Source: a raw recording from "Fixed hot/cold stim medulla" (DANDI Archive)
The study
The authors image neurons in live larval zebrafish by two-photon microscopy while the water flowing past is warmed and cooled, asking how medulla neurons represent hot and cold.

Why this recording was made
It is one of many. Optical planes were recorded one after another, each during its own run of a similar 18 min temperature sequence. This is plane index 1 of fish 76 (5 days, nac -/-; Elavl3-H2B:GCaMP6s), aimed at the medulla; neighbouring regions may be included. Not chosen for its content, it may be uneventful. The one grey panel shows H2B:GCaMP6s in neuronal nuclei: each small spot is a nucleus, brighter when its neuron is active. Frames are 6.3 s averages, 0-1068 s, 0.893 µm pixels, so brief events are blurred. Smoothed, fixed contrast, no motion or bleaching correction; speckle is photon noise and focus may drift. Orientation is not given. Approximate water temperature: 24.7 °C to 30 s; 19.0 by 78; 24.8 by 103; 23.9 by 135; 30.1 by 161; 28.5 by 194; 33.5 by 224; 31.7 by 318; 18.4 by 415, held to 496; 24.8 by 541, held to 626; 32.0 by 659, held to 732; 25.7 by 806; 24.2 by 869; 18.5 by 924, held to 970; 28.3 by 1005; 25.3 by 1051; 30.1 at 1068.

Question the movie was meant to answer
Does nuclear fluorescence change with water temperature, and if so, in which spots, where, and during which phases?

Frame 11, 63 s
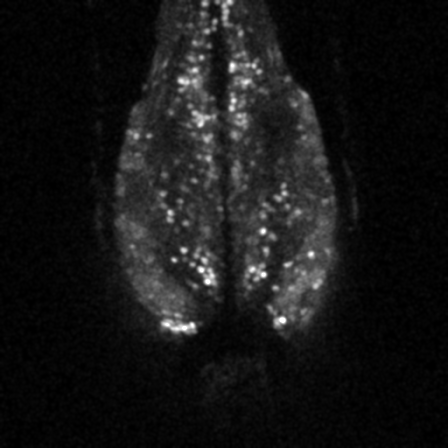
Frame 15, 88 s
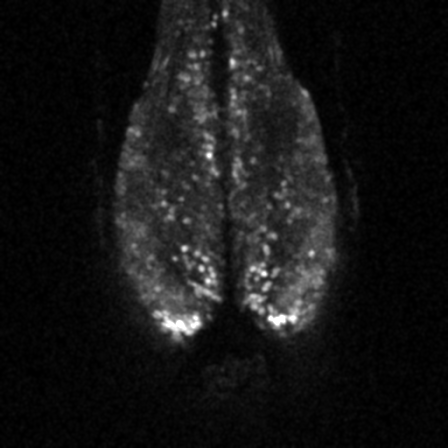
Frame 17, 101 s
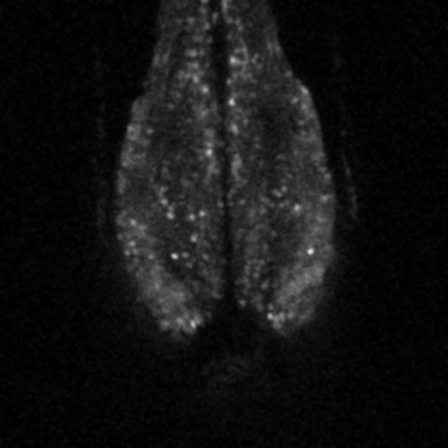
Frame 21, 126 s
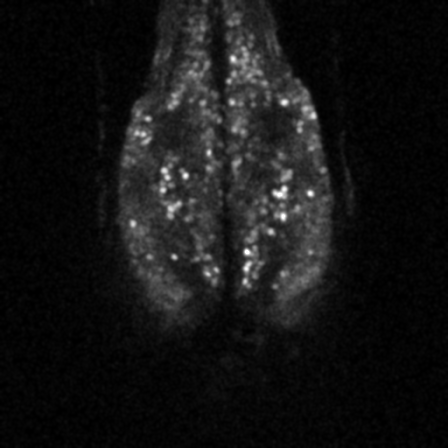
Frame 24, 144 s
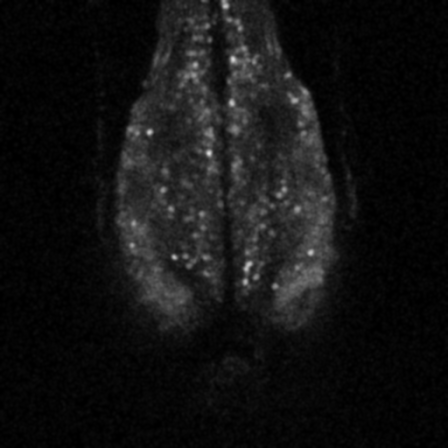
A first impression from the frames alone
Tip neurons switch on at a similar accumulated cooling, not at a fixed temperature, rate or delay. Seen: the tips light in all four large coolings: about 57-63 s, 352 s, 792-804 s and 917-930 s. From the stated temperatures (arithmetic), the water is then near 21, 27, 27-26 and 19 °C, and the delay from cooling onset ranges from about 30 to 70 s. The drop from the preceding temperature is more alike, roughly 3-6 °C. The tips stay dark during smaller drops: about 1.6 °C to 194 s, 1.8 °C to 318 s, 0.9 °C to 135 s, and under 3 °C by 1043 s. They also fade in the near-flat 823-873 s lull. Inference: these cells compare current temperature with a slowly updated memory of recent temperature and fire past a threshold. This goes beyond the notes' statement that they are late and slow. Against a simple version: if that memory adapts to cold, the long hold should quieten them and rewarming should stop them quickly, yet they outlast the long cold. Depth shifts could also set the onset.

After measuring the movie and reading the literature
Cooling cells follow recent cooling, not slow memory
In one imaging plane of one zebrafish larva, a paired cluster of medulla neurons lit up in four large coolings at very different water temperatures; in the 14 measured spots active all four times, the start fitted cooling over about the last half-minute better than a memory of two minutes or longer.

The biggest weaknesses come first. The finding rests on one plane of one fish and four coolings, it repeats fully in none of five other movies, depth could not be registered, and no tested model predicted a held-out cooling.

Within that limit, the paired clusters at the wide end of this dorsal medulla plane are genuine cold-activated neurons. Single nuclei brighten on both sides in four of four large coolings and not meaningfully in the small ones, one of which is unclean because the tissue was moving. Motion does not create the response: the cells are bright in the long cold and dim at the start at similar positions. Frame averaging and display clipping cannot produce it either; clipping only flattens the second, brightest response.

The first reader's central description is half right. In the 14 of 41 spots active every time, onset came at 21, 27, 26 and 18.5 °C, 30 to 72 s into cooling, after drops of 3.5, 4.6, 6.1 and 5.7 °C. The drop is more alike than temperature or delay, but it is not constant.

The proposed slow memory does not fit. A two-minute memory is worse than a plain drop in 14 of 14 spots. A 40 s memory is better in 11 of 14, or 14 of 14 allowing 8 s for the indicator. That short memory is hardly distinguishable from a smoothed cooling rate, which the reader had set aside. The improvement over a plain drop is modest without the lag correction, so a fixed drop whose threshold rises with repetition remains possible.

The first and fourth coolings are nearly the same step, yet the fourth response was weaker in 40 of 41 spots and about 28 s later in the 22 active in both. Slow memory of earlier warmth predicts the opposite. The cause is untested: habituation, state and depth all remain. Nearby cells fall less (median ratio 0.83 against 0.33), but 4 of 17 also lose more than half, and in the adjacent plane the order is reversed.

No simple rule explains everything. The spots keep 79% of their peak through the long cold, when recent cooling has gone, so a tonic cold component is likely (inference). A paired cluster in another fish follows nearly absolute cold. Two other planes of this fish show sudden hindbrain-wide surges, so the preparation was not stable across planes.

No source paper was found. Cold cells that report change beside cells that report steady temperature are known in ants, and change coding of cooling in mammals. What is left as new is a possible fish hindbrain case.

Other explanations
1) Slowly updated memory (two minutes or more), the first reader's account: about 5%. A memory of 120 s gives onset drops of 3.1, 2.7, 2.5, 6.0 °C, 240 s gives 3.3, 1.0, 1.4, 6.9 °C; worse than static drop in 14 of 14 ROIs.
2) Fixed drop from the pre-cooling level, with a threshold that rises with repetition: about 15%. Zero-lag CV is only slightly worse (0.21). 
3) Absolute cold threshold alone: about 5%. Onset spans 18.5-27.1 °C, R2 0.55. It had the least bad held-out score (-0.24), and it probably contributes to the sustained hold and fits the fish 85 cluster.
4) Cooling rate: not separable from the preferred account. Fitted 'drop' (tau about 25 s) and 'rate' (about 29 s) are nearly the same curve (R2 0.87, 0.86). The first reader's exclusion of rate is not supported.
5) Focus or displacement sets onset and amplitude: about 10%; very unlikely for the response itself. Tissue shifts with temperature (about -3.5 to +8 px; tip signal vs y shift r=-0.43). Against: tips are bright at 430-490 s and dim at 10-30 s at similar shifts, single nuclei resolve, non-tip pattern of episodes 1 and 4 correlates 0.87. For: plane 0 reverses the ratio, 4 of 17 neighbours also fall by more than half.
6) Unstable preparation as the main cause of the changing gain: about 15%. Later planes of this fish show hindbrain-wide surges; plane 1 does not.

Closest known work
PMC4558426 (opened by passages; ant antenna): two cold-sensitive neurons side by side, one coding temperature transients and adapting to steady temperature, the other coding steady temperature in a narrow range. Same: change-coding and steady-coding cold cells are neighbours. Differs: insect sensory neurons, spikes.
PMC9946826 (opened by passages; mouse cortex): cooling responses reflect magnitude of change, stated as consistent with primary afferents and spinal neurons; cool cells are transient or sustained. Same: relative, not absolute, coding of cooling. Differs: mouse cortex, fast steps.
PMC10624821 (not opened, opening only): Drosophila second-order thermosensory ON responses independent of absolute temperature. Differs: respond to both directions.
PMC12151342 (opened by passages): zebrafish temperature behaviour; no such cells in the passages read.
Left as new: only the location (rostral edge of dorsal larval medulla, inferred anatomy) and the weaker late response, both from one plane. Recalled, not found by search: Ran and colleagues 2016 on mouse spinal cold neurons; a lead only.

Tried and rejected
Five thresholded models with leave-one-episode-out testing: none generalised, some parameters at bounds, so none is used as a winner. My first statement that neighbours are unchanged in episode 4 rested on three chosen cells; counting all 17 corrected it to 9 of 17 keeping at least 80%. Likewise neighbours are not uniformly silent in episode 3: 5 of 17 respond. Brain width as a depth gauge is too weak: planes 0 and 1 differ by about 4 px and frame noise is 1-2 px. Spreading-wave reading of tip recruitment: recruitment takes tens of seconds and both sides light in parallel; no wave established. Averaging and display: 6.3 s frames limit onset to about one frame, far below the 28 s matched-pair difference; fixed contrast clips episode 2 (up to 980 pixels; 12 of 41 tip ROIs near ceiling, and 4 of 41 in episode 1), so episode 2 amplitude is a lower bound, while the episode 1 to 4 fall would only be underestimated. A check stopped with an error after the main movie; redone in a check. Side observation, outside the claim: planes 5 and 8 of this fish show hindbrain-wide surges lasting minutes (81-90% of tissue pixels more than doubling within about two frames at 332, 226 and 697 s), cause unknown.

